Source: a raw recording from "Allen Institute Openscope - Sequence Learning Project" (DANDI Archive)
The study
Head-fixed mice on a running wheel passively watch three 2 s greyscale natural movie clips (A, B, C) while two-photon imaging records visual cortical areas. Sessions with random order come before and after training sessions, in which A-B-C is repeated for 50 min and followed by 20 min of random order. The study asks whether neurons come to predict a learned sequence.

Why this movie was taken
It is one raw excerpt of many, not chosen for its content, and may be uneventful. Awake female mouse 686385 (161 days old, Cux2-CreERT2;Camk2a-tTA;Ai93), training session, one earlier A-B-C session on record, repeats 255-265 of 500, 25 min in. Posteromedial visual cortex (PM), 175 µm deep. GCaMP6f in upper-layer excitatory neurons brightens when a cell fires. Left: fluorescence, fixed contrast. Right: same field as dF/F against each pixel's median in this clip, black 0% to white +61%; flickering speckle is noise. Clips run back to back: A from -1.2 s, B 0.8 s, C 2.8 s, A 4.8 s and so on, each sequence taking about 6 s. Recorded running speed is 0 throughout. The clip lasts 59.26 s (142 frames, about 0.42 s apart, 4 raw frames averaged in each), so fast events are blurred. Pixels 1.2 µm; motion-corrected by the authors, cropped, shrunk and smoothed. The picture may be rotated or mirrored.

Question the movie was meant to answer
Which cells, if any, change brightness during the repeated sequence, when, and is there any consistent relation to the clips?

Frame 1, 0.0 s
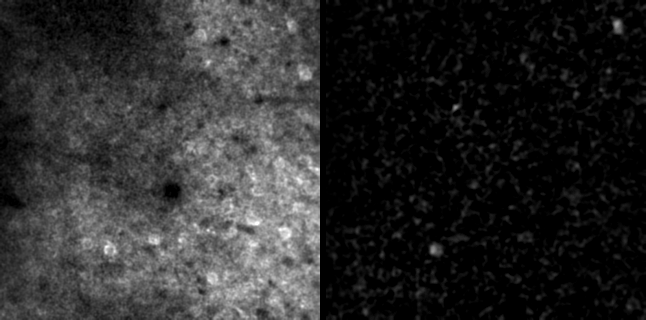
This is a network of layer 2/3 excitatory neurons in PM, a higher visual area that receives input from primary visual cortex and is shaped by local inhibition and feedback. When a neuron fires, calcium enters through voltage-gated channels and binds GCaMP6f. The signal rises quickly and fades over several hundred milliseconds, so brightness reports recent spiking rather than voltage. The somata appear as rings because the indicator is largely kept out of the nucleus, and they sit in a haze of labelled dendrites and axons. Unlabelled blood vessels leave dark gaps, the round one probably a vessel cut across, and the broad dim region is probably shaded by a vessel at the surface.

The experiment asks whether repeating A-B-C makes cells respond to, or anticipate, particular clips. The mouse is stationary, which removes running as a drive, though arousal could still vary.

About 1.2 s into clip A, activity is sparse, as is common in upper layers. Two somata stand modestly above their own medians: a bright ring well away from the round vessel, on the side opposite the shaded region, and another near the far corner of the brighter tissue. A smaller spot near the middle may be a process or noise. The close-up tissue is nearly silent. One frame cannot link either cell to clip A.

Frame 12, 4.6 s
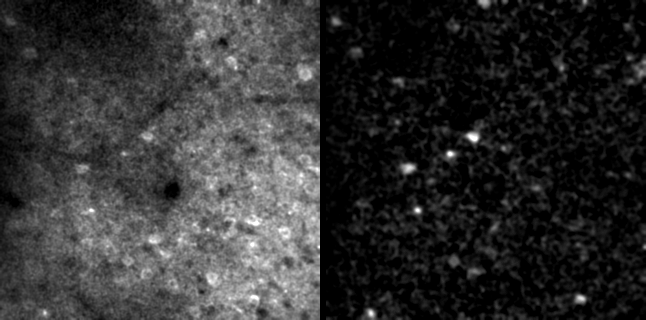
Different small groups of neurons fire in turn as the clips pass, so the network stays sparse rather than driven as a whole. Late in A one soma flashes at 0.4 s. At the A-to-B change another near the ring noted earlier, which has itself faded, lights up strongly enough to show a proximal process, probably from a burst of spikes. It is still bright at 1.7 s and gone by 2.5 s, as expected while calcium is cleared and GCaMP6f unbinds. A neuron at the field's border rises about 1 s into B, and late in B two cells beyond the round vessel flash and fade by 2.9 s.

By 3.4 s, 0.6 s into C, one soma near the small vessel, another in the brighter tissue and a third at the field's edge fire strongly. A small structure near the round vessel, on its shaded side, joins at 4.2 s, and by 4.6 s a scattered group brightens together, some in the shaded tissue. The diffuse background rises too, but resting somata and vessels keep their pattern, so shared visual drive or an arousal change explains this better than a shift of focus. With one pass, none of this timing can yet be tied to a clip.

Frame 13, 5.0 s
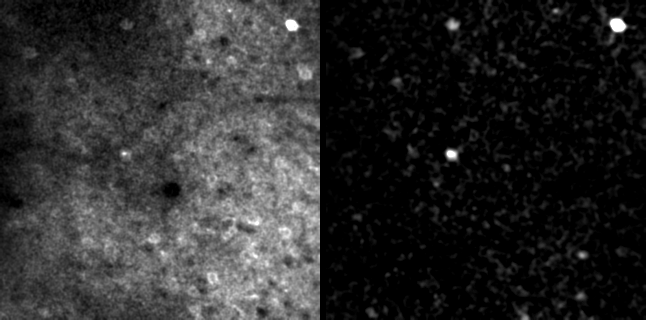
One neuron has fired a strong burst just after the change from C to A, while most of the late-C group has gone quiet. The active soma, near the far corner of the brighter tissue, was silent one frame earlier and saturates the display about 0.2 s into A, so its usual ring is hidden. An onset this close to the switch leaves time for a visual response in PM, but with 0.4 s sampling and a single pass, a very late C response, anticipation or spontaneous firing remain possible until the next C-to-A change, near 10.8 s.

The small bright structure near the round vessel stays active and strengthens, so its calcium probably rose again rather than merely lingering. A ringed soma in the shaded tissue also brightens modestly.

Several other late-C signals vanish together within 0.4 s. Short bursts can do this: the soma that fired at the first A-to-B change fell from about 58% to 12% above its median between two frames. The resting rings and vessels keep their pattern, so the late-C group is best read as brief firing rather than a change of focus.

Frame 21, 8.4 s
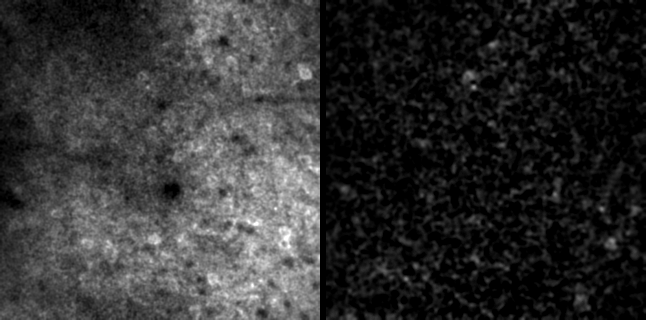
The network returns to sparse firing through clip A, then a new small group fires in B. The strong burst at the first A-to-B change does not recur at the second: a similar one near 6.8 s should have shown at 7.1 s, yet its soma stays near its median. One missed repeat argues against a reliable response to that change but does not exclude an occasional one.

The corner soma stays bright at 5.5 s and is gone by 6.3 s, consistent with calcium clearance after a burst. The small structure near the round vessel drops almost to baseline within 0.4 s, as a short burst would. During A, a soma in the shaded tissue and a small signal near the round vessel brighten briefly.

At 7.6 s, 0.8 s into B, a compact structure in the brighter tissue saturates, a soma in the shaded tissue brightens strongly and a neighbour of the first A-to-B soma rises. The border neuron follows at 8.0 s, 1.2 s into B, close to the phase at which it rose in the first B, which makes it a first candidate for B-related activity. By 8.4 s only weak signals remain, while the diffuse background rises, most likely from activity in the neuropil.

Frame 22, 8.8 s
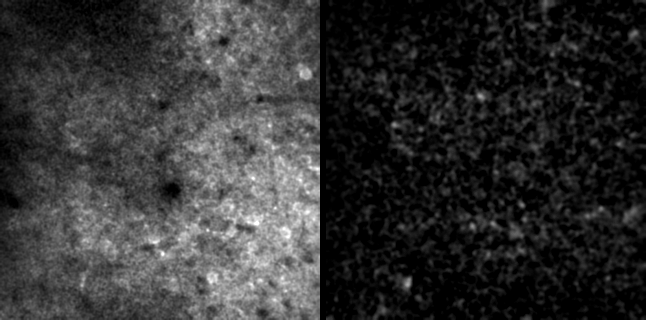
No neuron fires a clear burst as B gives way to C at 8.8 s, and the somata stay near baseline. The weak somatic signals of 8.4 s have faded, replaced by small, scattered ones barely above the speckle. The clearest is a short, thin structure on the far side of the round vessel from the corner soma, perhaps a dendrite with slightly raised calcium.

The diffuse background, which rose during B, is now at its highest so far. The resting rings and vessels keep their pattern and position, so a slip of the focal plane is an unlikely cause. A broad rise without bright somata more likely sums weak calcium signals in many dendrites and axons of the neuropil, which receives the shared visual and feedback input; stray screen light could add a little. The faint spots should still not be read as spiking, because they barely exceed noise.

The first B-to-C change also brought no strong burst at the switch itself, but two passes cannot show that PM ignores this transition.

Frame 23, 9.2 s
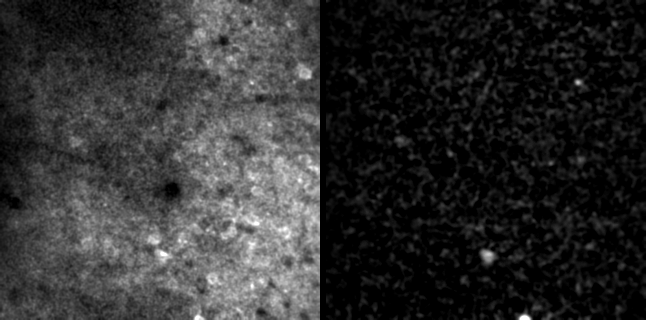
Two neurons have probably fired bursts early in clip C, while the network around them stays quiet. One, at the field's edge, was inconspicuous at 8.8 s and now saturates the display, although the border cuts off part of it. The other, a compact soma beside the small vessel, rises more modestly. At about 0.4 s into C, there has been time for visual input to reach PM, but spontaneous firing fits too.

The same two cells were bright in the first C, at 3.4 s, about 0.6 s into that clip. Repeating at nearly the same phase makes them candidates for C-related activity, although two passes could coincide by chance.

The resting rings and vessels look as they did before, so both signals are most simply read as calcium rising in cells that stay in the plane. The network therefore passes from a broad, weak background rise at the end of B to a few discrete cells at the start of C, the sparse pattern seen throughout.

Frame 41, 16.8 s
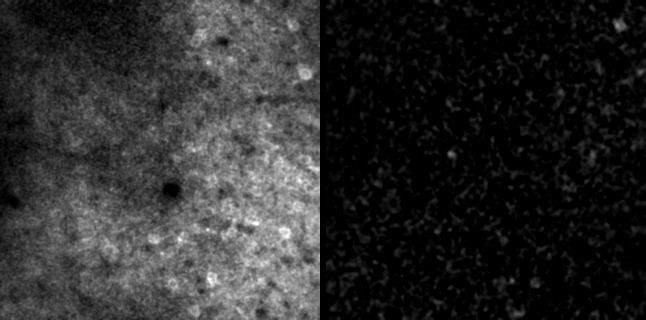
A small group of neurons fires late in the second clip C, and one of its members recurs late in the third. The vessel-side soma falls back after 9.2 s and bursts again at 10.5 s. A neighbour, the small structure near the round vessel and two somata in the brighter tissue are also active. The small structure also fired at 4.2-5.0 s and rises again at 16.4 s, 1.6 s into the third C, so it becomes a late-C candidate. The edge soma stays quiet in that C, so its response is not reliable.

The corner soma is silent at 10.5 s, saturates at 10.9 s, about 0.1 s into A, and is still bright at 11.8 s. It is silent again at 16.4 s and starts to rise at 16.8 s, at the next C-to-A switch. Its onset, rather than its fading signal, now coincides with three such switches in a row, which favours a response to A.

During the third B, a soma in the shaded tissue saturates at 13.4-13.9 s, and the border neuron peaks at 13.9 s, 1.1 s into the clip. The border neuron has now risen about 1 s into each of three Bs, which strengthens it as a B candidate.

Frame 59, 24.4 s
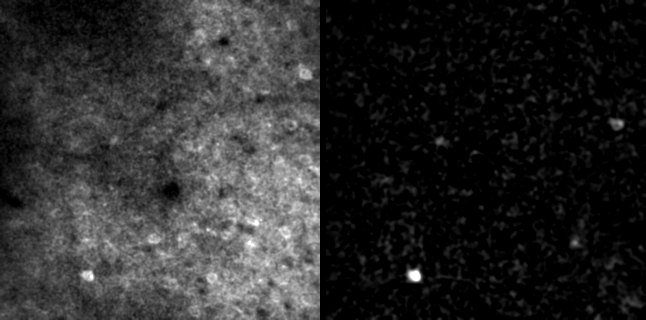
The corner soma answers two more passes of clip A while other neurons keep taking turns. It saturates at 17.2 s, 0.4 s into A, completing the rise that began at the switch, and again at 23.1 s, 0.3 s into the next A, after being silent just before the clip at 22.7 s. Each time it is near baseline again by about 1.3-1.5 s. A sharp onset at the switch, with nothing in late C, favours a response to A over anticipation.

In the B between, the border neuron rises about 0.9 s in, as in the earlier Bs, and the shaded soma that fired at 13.4 s rises modestly. In C, the edge soma saturates at 21.4 s, 0.5 s in, its third response in four Cs. At 21.9 s a soma in the shaded tissue brightens with a faint thin process beside it, which suggests calcium rose in a dendrite too. The small structure near the round vessel fires at 22.3 s, late in C for the fourth time.

At 24.4 s, 1.5 s into A, a soma far from the corner saturates. The same cell fired at 0.4 and 12.6 s, also late in A, but not in every A, so it is an intermittent late-A candidate.

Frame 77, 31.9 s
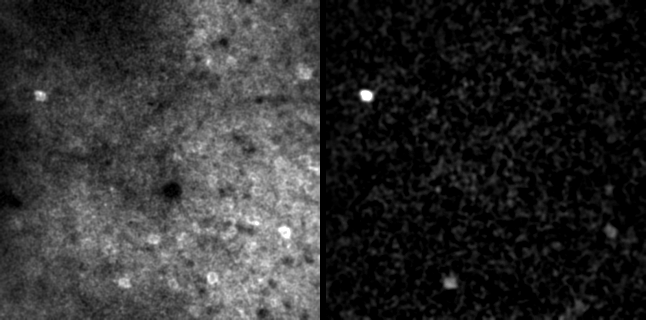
Several neurons now look tied to particular clips, although firing stays sparse. The corner soma is silent at 28.6 s, saturates at 29.0 s, less than 0.2 s into A, and is near its median by 30.3 s. With no signal in the last frame of C, a response to A is more likely than anticipation.

The shaded soma brightens 0.3-1.2 s into one B and saturates 1.1 s into the next, with no clear signal between. It also fired at 13.4 s and weakly in the B after, so it is a B candidate whose strength varies widely.

During the first of these Bs, the border neuron lights its soma and several dendrites at 25.6 s, probably as spikes back-propagate into them. The branches are gone by 26.5 s, and only the soma remains faintly visible at 26.9 s. This cell has now risen about 1 s into each of the first five Bs, but only weakly in the sixth. By 28.2 s, mid-C, the network is almost silent, and the edge soma misses this C. These relations are therefore repeatable in phase but not guaranteed on each pass.

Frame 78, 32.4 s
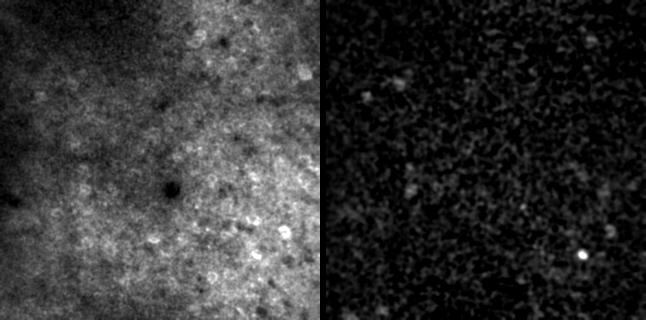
Firing passes from one small set of cells to another late in clip B. A compact structure close to the brightest ringed soma, near its median at 31.9 s, now saturates the display, probably as calcium rose in a burst. It is smaller than that neighbouring ring, so it could be part of a soma or a thick process. The same structure saturated 0.8 s into B at 7.6 s but not in the Bs between, so it is at most an occasional B responder. Clip C starts only near 32.8 s, so this cannot be a response to C.

The B-candidate soma in the shaded tissue falls from saturation to about 19% above its median within 0.4 s, and a second soma active at 31.9 s drops toward baseline. Other bursts here have lost most of their signal in one frame, so calcium clearance is sufficient. The brightest ringed soma stays about 20% above its median, a modest late-B signal of its own.

The diffuse background has risen again in B, as it did before 8.8 s, while the resting rings and vessels keep their pattern. Faint new patches in the shaded tissue are hard to separate from this neuropil-like rise.

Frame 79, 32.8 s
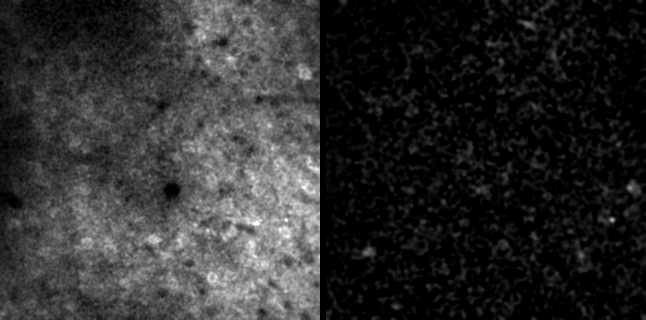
The network falls nearly silent as clip B gives way to C, and no neuron fires a clear new burst. The compact structure that saturated at 32.4 s drops to a faint patch within 0.4 s, just as it did after its burst at 7.6 s. This is fast but plausible for a brief calcium transient: the corner soma also loses about three quarters of its signal per frame once its firing has stopped.

The brightest ringed soma returns to its median, and the diffuse background falls with it. Resting rings and the vessels keep their pattern and position, so the losses are best read as calcium being cleared after late-B firing, with no need for a shift of focus. The burst I proposed at 32.4 s therefore stands, although one frame cannot say how many spikes it contained.

A soma near the field's edge, a spot beside the brightest ring and a cell in the dimmer tissue rise only weakly, near the level of the noise. This frame falls at the switch itself, too early to show a response to C.

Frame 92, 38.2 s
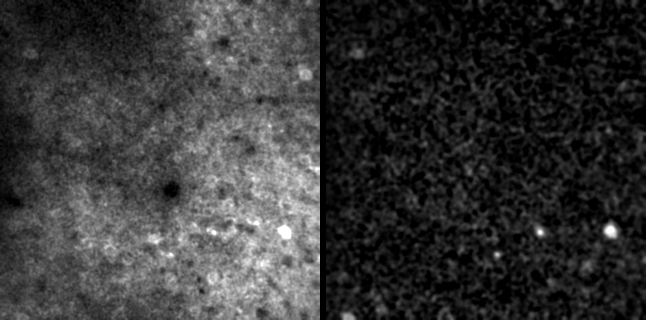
Neurons again fire one or a few at a time, and the corner soma answers A once more. Clip C brings only modest signals, but from familiar cells: the edge soma and a soma in the brighter tissue at 33.6 s, then the small structure near the round vessel late in the clip. The corner soma is silent at 34.5 s, bright at 34.9 s, at the switch, saturated at 35.3 s and near baseline by 36.6 s. An onset locked to the switch favours a response to A over earlier anticipation.

The intermittent late-A soma fires at 36.6 s, 1.7 s into A. In B, a soma below the round vessel fires at 37.4 s and fades. The border neuron rises at 37.8 s, 0.9 s into the clip, which supports its B relation, while the shaded B candidate rises only weakly.

At 38.2 s, 1.3 s into B, the brightest ringed soma saturates, as expected for a strong burst, and a smaller structure brightens too. That soma was also raised late in the previous B. The diffuse background is at its highest so far, while the resting pattern of rings and vessels is unchanged, so a broad neuropil rise during B is likelier than axial motion.

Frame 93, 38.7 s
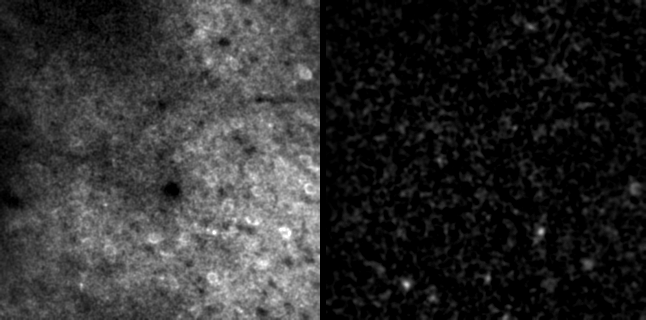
The network falls back toward silence as B ends, and the late-B burst is cleared. The brightest ringed soma drops from saturation to about 9% above its median within 0.4 s and shows its resting ring again. A burst fills the display because cytoplasmic signal saturates it and spreads over the nucleus in the blurred image, so the change from disc to ring is what clearance alone would produce. Neighbouring rings keep their shape and the vessels stay put, which leaves no sign of a slip in focus. The soma was also raised late in the previous B, so it is a tentative, inconsistent late-B candidate.

The smaller structure nearby dims more slowly, as expected for decaying calcium in a process or small part of a cell. The diffuse background falls by more than half, in step with the end of the clip. A new spot on the shaded side of the round vessel and an edge soma rise weakly and cannot be separated from noise. Clip C begins only near 38.8 s, so none of this is a clear C response.

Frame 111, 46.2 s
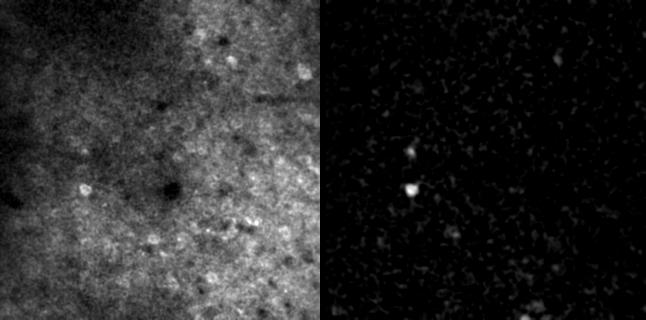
The corner soma answers another A, while firing elsewhere still moves between different cells. It is silent at 40.8 s, just before the switch, and saturates at 41.2 s, 0.3 s into A, when a small spot and faint thin signals appear nearby, perhaps its dendrites filling with calcium. It fades by 42.4 s, as expected after a brief burst. Late-C anticipation is now hard to reconcile with its silence before every switch so far.

Two somata are active at 42.0-42.5 s, 1.2-1.6 s into A, one beside the small vessel in the brighter tissue. Neither is the late-A soma of 24.4 s, which lies elsewhere and stays near its median, so that relation is intermittent.

Another neuron fires 0.9 s into B, when the border neuron and the shaded soma rise only weakly. Early in C the edge soma saturates at 45.4 s, 0.5 s into the clip, the same phase as in earlier Cs. It has fired in five of eight Cs and in no other clip except as fading signal. By 46.2 s, 1.4 s into C, a soma on the shaded side of the round vessel bursts with a smaller structure nearby. Neither was evident 1.1 s into the previous C.

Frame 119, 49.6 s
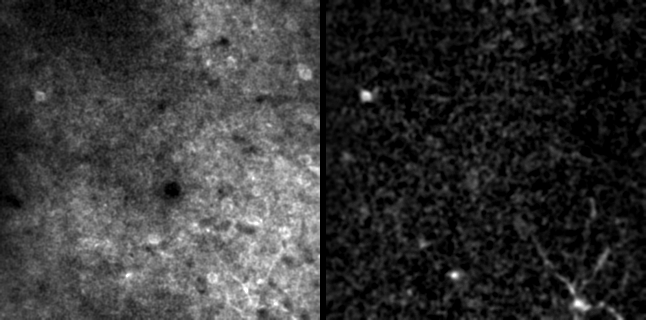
The corner soma gives another clean response. It is silent at 46.7 s, just before the C-to-A switch, saturates at 47.1 and 47.5 s, 0.2-0.6 s into A, fades by 47.9 s and is gone by 48.3 s. Onset within about 0.2 s of the switch favours a visual response to A over late-C anticipation. A second soma near the field's border saturates with it at 47.1 s and is gone in the next frame; it had not fired so strongly before, so it is no reliable A cell.

Two other somata near the round vessel fire as C ends and are silent by 47.5 s. One of them also fired late in the first C. The shaded B candidate rises weakly 0.4 s into B and strongly at 0.8 s, which revives that idea.

The border neuron also lights its soma and several branching dendrites 0.8 s into B, as at 25.6 s, probably because back-propagating spikes open calcium channels along them. Its soma has risen in most Bs, though only weakly in some, so it is the most consistent B cell. The diffuse background is high, as in other Bs, but the tissue has not moved measurably, so the branches are real calcium signals.

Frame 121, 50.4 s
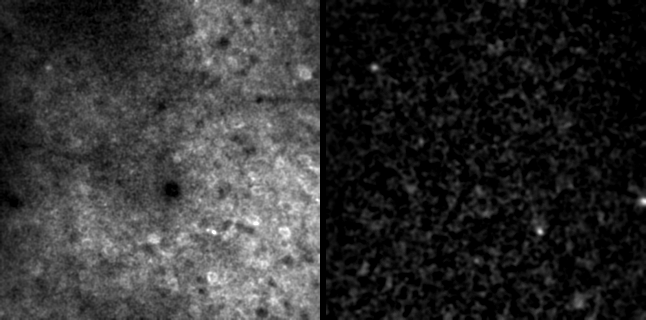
The active set turns over within clip B, as one group of neurons clears its calcium and another begins to fire. In the border neuron, the branches fade first, while the soma still saturates at 50.0 s and is only modest by 50.4 s. Thin dendrites have more membrane per volume and usually clear calcium faster, which fits a back-propagating burst. The shaded soma decays over the same frames, as expected after a brief burst, and the bright spot below the round vessel also fades in steps rather than vanishing at once.

A structure at the field's side edge rises 1.2 s into B and is stronger at 1.6 s, before C starts near 50.9 s. It is a different cell from the edge soma that fires early in C, so it adds no support to that relation. A compact structure beside the small vessel also lights at 50.4 s. The same structure fired at 38.2 s, 1.4 s into B, so it may be a late-B responder. A spot in the shaded tissue, away from the faded soma, is weaker and could be noise. Resting rings and vessels keep their pattern throughout.

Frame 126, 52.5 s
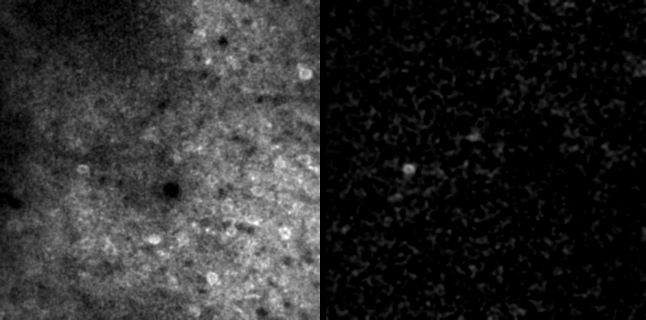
The neurons active late in B clear their calcium, different sites light briefly in C, and one soma fires as C ends. The side-edge structure fades at 50.9 s and is nearly gone by 51.3 s, so its rise belongs to late B. The compact structure beside the small vessel and the spot in the shaded tissue drop out within a frame or so, as brief signals do.

At the switch itself, a small structure below the round vessel saturates, too early for a response to C. A site beside it brightens at 51.3 and 51.7 s and is gone by 52.1 s, when the network is almost silent. That site also lit 0.9 s into C at 9.7 s and 0.6 s into C at 21.4 s, so it may respond to C on some passes. The edge soma does not fire in this C.

At 52.5 s, 1.7 s into C, a soma on the shaded side of the round vessel appears as a clear ring, as expected when calcium rises in cytoplasm around an unlabelled nucleus. It is not the soma of 46.2 s, which lies about 25 µm away. It did fire at 4.6 and 34.5 s, also late in C, so it is an intermittent late-C candidate in its own right.

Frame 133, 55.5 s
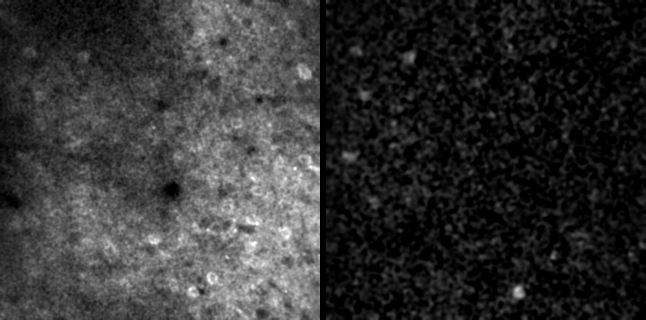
The corner soma answers A again, joined this time by two other neurons. It is silent late in C, bright at 53.0 s, about 0.1 s into A, saturated at 53.4 s and faint at 53.8 s. The frame at 53.0 s lies so close to the switch that its exact onset is uncertain by a few tenths of a second, but there is no earlier rise. The small structure near the round vessel, usually a late-C cell, also brightens at 53.0 s.

Two somata beyond the round vessel saturate at 53.4 s, one of them the cell that fired at the first A-to-B change. All three lose most of their signal in the next frame, about as fast as the corner soma has fallen on other passes, so clearance is enough to explain it. The other soma, beside a bright resting ring, brightens again 0.7 s into B, showing that its firing is not confined to A.

At 54.6 s the intermittent late-A soma rises modestly, and a soma on the shaded side of the round vessel brightens too. This is the cell that fired late in C at 46.2 s, so its firing is not tied to C. At 55.5 s, 0.6 s into B, the shaded B candidate begins to rise as the diffuse background increases.

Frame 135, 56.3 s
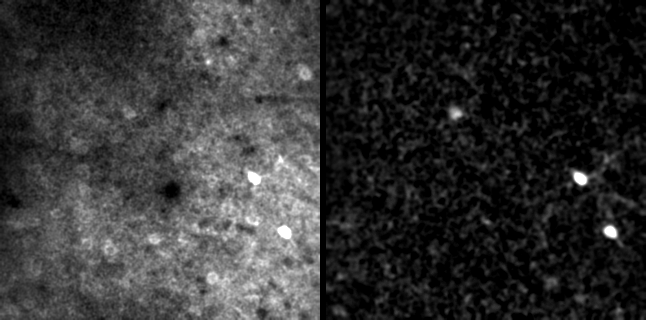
Late in clip B, two neighbouring neurons beyond the round vessel fire strong bursts almost together. Both are near baseline at 55.9 s, 1.0 s into B, and saturate at 56.3 s. Faint thin processes appear beside them, probably dendrites filling with calcium as spikes back-propagate. One soma normally shows a clear ring and now looks filled, because its signal saturates the display. Each has fired late in B before, the ringed cell at 38.2 s and the other at 2.1 s, but not together, so late-B drive is possible though unreliable. Quiet rings and vessels keep their pattern, and focus cannot explain such strong paired signals. C starts only near 56.8 s, so anticipation and spontaneous co-firing also remain possible.

In the shaded tissue, the B candidate strengthens at 55.9 s, 1.0 s into B, and falls to a weak signal by 56.3 s, as expected after a brief burst. The border neuron rises modestly at the same moment. Both have now fired in most Bs, so a response to the clip is more likely than chance. A different soma, nearer the round vessel, then rises moderately.

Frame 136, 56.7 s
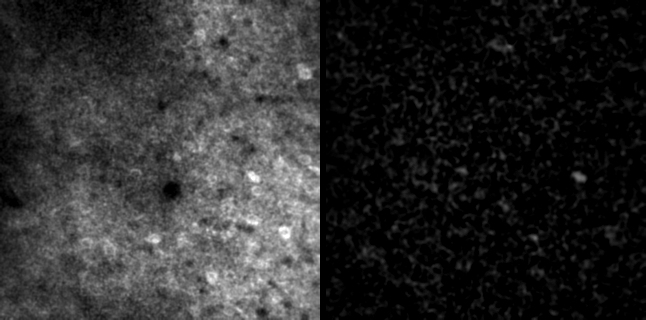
The late-B signals collapse within 0.4 s, and no neuron takes over as C is about to begin, so the network is almost silent at the switch. Of the paired cells beyond the round vessel, the one nearer the border's middle keeps a modest signal, about 23% above its median, as expected while calcium from a real burst is still being cleared. The other, with the bright resting ring, falls to about 8%, the same fast drop it showed after 38.2 s, and its ring is visible again.

The quiet rings around them keep their shape and the vessels do not move, so both cells probably fired brief bursts that ended before this frame. The ringed cell has now burst 1.3-1.4 s into B on two passes and risen modestly on a third, so it is a weak late-B candidate: its phase repeats, but it is silent in most Bs. The moderate soma in the shaded tissue also fades. The diffuse background falls at the same time, much as it did at the end of B at 38.7 s.

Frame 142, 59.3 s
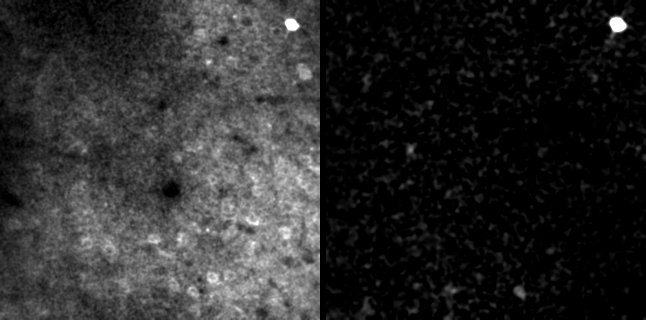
The corner soma ends the movie with another strong response to A. It is silent at 58.4 s, rises faintly at 58.8 s as C gives way to A, and saturates at 59.3 s, 0.4 s into A. Resting rings and vessels are unchanged, so this is a burst. The cell has now saturated the display after all ten C-to-A changes, each time beginning in the frame at the switch or the next one, and never with a rise a full frame before it. The faint signal at 58.8 s fits this, because that frame averages about 0.4 s around the switch. A response to the onset of A is therefore the simplest reading, although fixed order alone cannot separate A from "after C".

C itself begins nearly silent, and the edge soma misses this pass. At 58.4 s, 1.5 s into C, a soma on the shaded side of the round vessel brightens. It also fired late in C at 4.6, 34.5 and 46.7 s, so it is a genuine late-C candidate. It fades as a second shaded soma and the small structure near the round vessel light, and all are near baseline by 59.3 s.

